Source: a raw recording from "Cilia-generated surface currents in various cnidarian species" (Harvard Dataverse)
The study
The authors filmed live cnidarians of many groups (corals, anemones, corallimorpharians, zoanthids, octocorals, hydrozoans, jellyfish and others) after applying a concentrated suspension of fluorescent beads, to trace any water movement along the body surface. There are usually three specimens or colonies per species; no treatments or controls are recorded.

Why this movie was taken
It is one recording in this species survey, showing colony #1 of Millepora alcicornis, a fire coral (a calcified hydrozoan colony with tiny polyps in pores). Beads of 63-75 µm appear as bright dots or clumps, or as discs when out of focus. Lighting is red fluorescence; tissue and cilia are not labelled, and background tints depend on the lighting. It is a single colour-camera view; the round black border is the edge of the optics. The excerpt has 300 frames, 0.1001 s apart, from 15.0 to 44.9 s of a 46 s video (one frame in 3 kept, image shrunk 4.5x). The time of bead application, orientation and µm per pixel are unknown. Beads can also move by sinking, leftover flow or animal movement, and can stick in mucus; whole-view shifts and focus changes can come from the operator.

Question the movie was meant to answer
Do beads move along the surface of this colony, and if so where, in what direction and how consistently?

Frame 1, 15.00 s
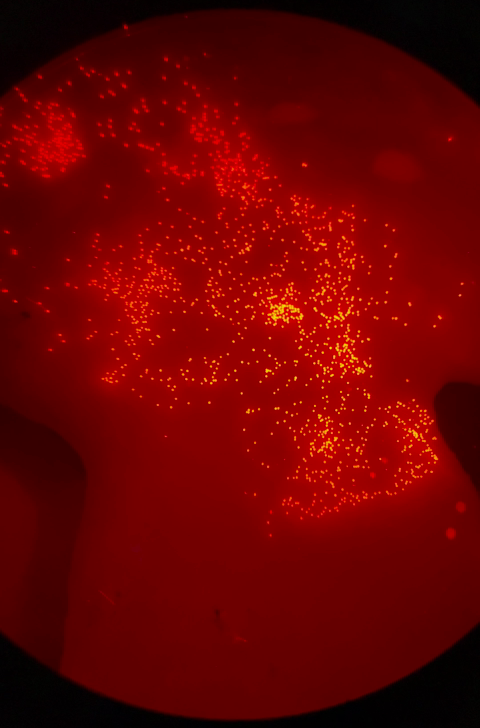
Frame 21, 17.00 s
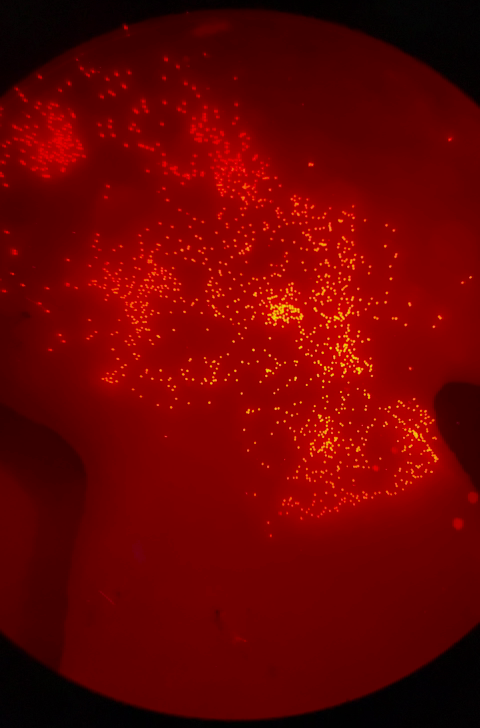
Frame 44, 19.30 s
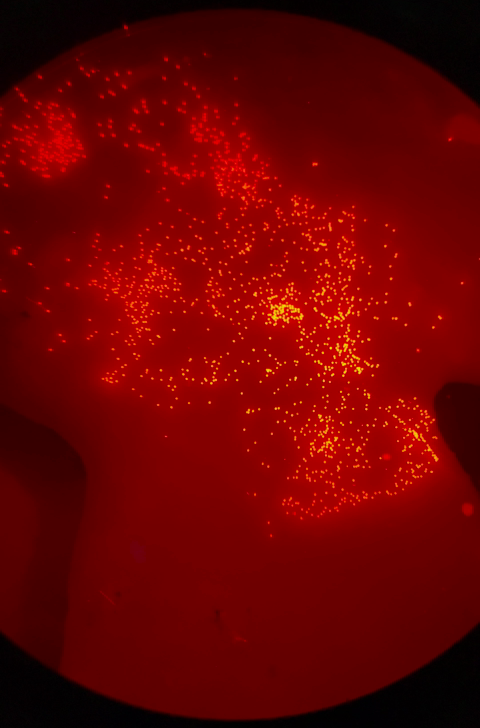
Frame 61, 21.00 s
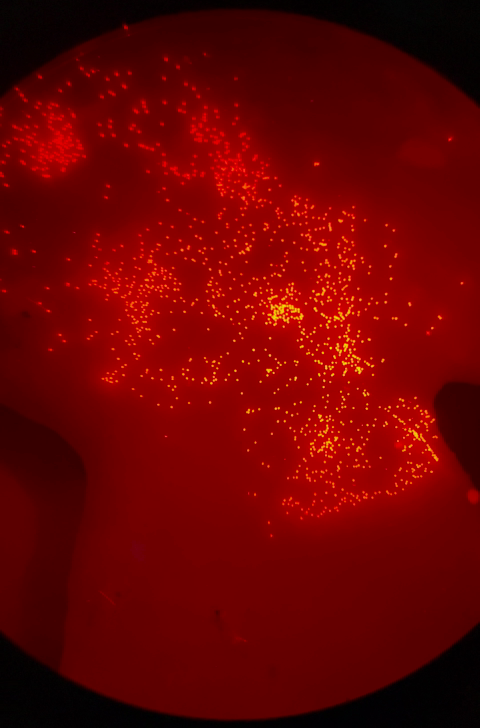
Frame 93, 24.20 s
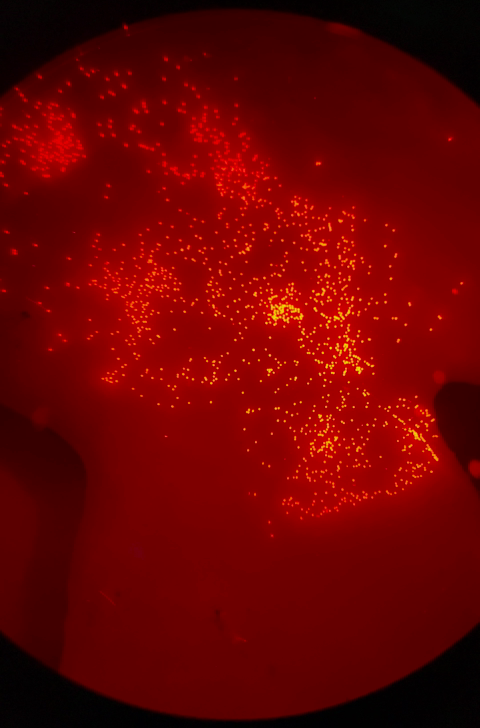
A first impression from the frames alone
Scattered grains on the lobe collect into one narrow, straight, lasting line. Seen: at 15 s the lobe carries a loose diagonal band. By about 21-24 s grains just below it have moved up into it and stopped, leaving a thin straight file that reaches the lobe's tip and holds to the end while discs pass over it. Water sweeping loose grains would not normally make so sharp a line without something to stop them. Inference: candidates are a taut mucus strand or fibre, a skeletal ledge or groove, or a line where two opposed surface flows meet. If cilia or mucus make it, a fire coral would be organising particles on its outer epithelium, which the background does not describe.

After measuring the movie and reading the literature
A few drifting beads stop at a line
On one lobe of one fire coral, about six slowly drifting beads reached a line of beads that was already there and none was seen to come out the other side; what stops them is untested, and beads stop in many other places too.

What this movie cannot show comes first: nothing here tests what lies under the line, and the test of whether it stops beads better than other places did not single it out. Among virtual lines of the same direction elsewhere on the colony, a quarter of those reached by at least four beads also had no crossing. Most early movers elsewhere that could be followed to the end had stopped too, 80 of 135.

What is seen is modest and real. On the lobe beside the dark gap a diagonal row of beads is present from the first frame: its clump, upper part and tip do not form during the clip. The lower third fills in and straightens. Bead light within 2 px of its axis rises from 68% to 91% of the local total by frame 61 and to about 94% by frame 121. In kymographs across the row about six beads reach it from below, five joining clearly and one just touching, and none of the six appears on the far side. The automatic tracker found four arrivals and no crossing, but tracks end when beads merge, so the kymographs carry this claim.

Across the lower field loose beads creep up and to the right at about 0.25 px/s, and the number moving falls from 191 to 144 to 84. Suspended beads over the lobe travel the same way at about 8 px/s. Residual water movement rolling weakly attached beads is the simplest inference; the authors say imaging began after the water had settled, which speaks against it, though the discs are moving. Beads beyond the row move away in the same direction, so two opposed streams do not meet here.

The row may mark a skeletal edge, a stuck mucus thread or a fibre, or simply beads jammed against beads. Brightness differs across it, but glow and the dark gap confound this. It does not visibly flutter, and nothing moves along it, so cilia are not needed.

Averaging and projection did not create the change: single frames show it, and the view is stable. The excerpt starts at 15 s, so the row's origin is missing; downsampling hides thin filaments. Colony #2 shows no comparable row and no strong shared drift: one line, in one of two movies.

The source paper (PMC13111671) reports no surface flow in Millepora and beads that adhere. This result is compatible with that and adds a small passive detail.

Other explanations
1. Jamming on beads already stuck (25%, passive, included above). For: clump already present; null test not passed; stopping is common. Against: does not by itself explain the line's narrowness over 64 px.
2. Active mucus or cilia of the epithelium, 8%. For: beads stay where they arrive. Against: beads share the discs' direction, movement dwindles, on-line motion along the row is -0.010 to 0.001 px/s; source reports no Millepora surface flow.
3. Taut free strand, 5%. For: thin shape and slow straightening; line jitter 0.036-0.042 px is slightly above the static-bead median 0.029. Against: it is within their 5-95% range, 0.013-0.16; no filament seen in the gap.
4. Two opposed flows meeting, 2%. For: narrow and lasting. Against: beads on both sides move the same way.
5. Extended dactylozooid lying on the surface, 2%. For: thin shape. Against: no bending or contraction in 30 s.
6. Chance alignment, 3%. For: short alignments in both movies and larger gains at other clumps. Against: about 6 arrivals and a persistent row.

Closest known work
PMC13111671 (opened, passages): nearest. Same dataset and species; beads adhere and no organised surface flow is claimed. What is left as new: in one movie, slow one-way creep of loose beads and about six joining a pre-existing row, details the passages do not describe.
PMC13319206 (opened, passages): black corals with beating epidermal cilia and tracer speeds of about 271-341 um/s. Differs: active transport, another group, no stopping line.
PMC4740404 (not opened, abstract only): mucus of Lophelia imaged; bears only on the mucus-thread candidate.
PMC9473484 (not opened, abstract only): sponges move particle-trapping mucus; another phylum.
Seven searches gave no paper on particle lines on Millepora.

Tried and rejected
Opposed flows: same-direction drift on both sides. Free fluttering strand: jitter not outside static beads. Camera shift: negligible. Visible filament or ledge: high-pass images gave no clear answer because of bead glow. Tracker's zero crossings: weak because merged tracks end, so replaced by kymographs. Special barrier by matched virtual lines: not established, 25% of comparable lines also had no crossing. Special gathering by strip scan: not established, other clumps gain more, e.g. (335,365) 0.09->0.70. Row of suspended beads in colony #2: drifts off and defocuses, not comparable.

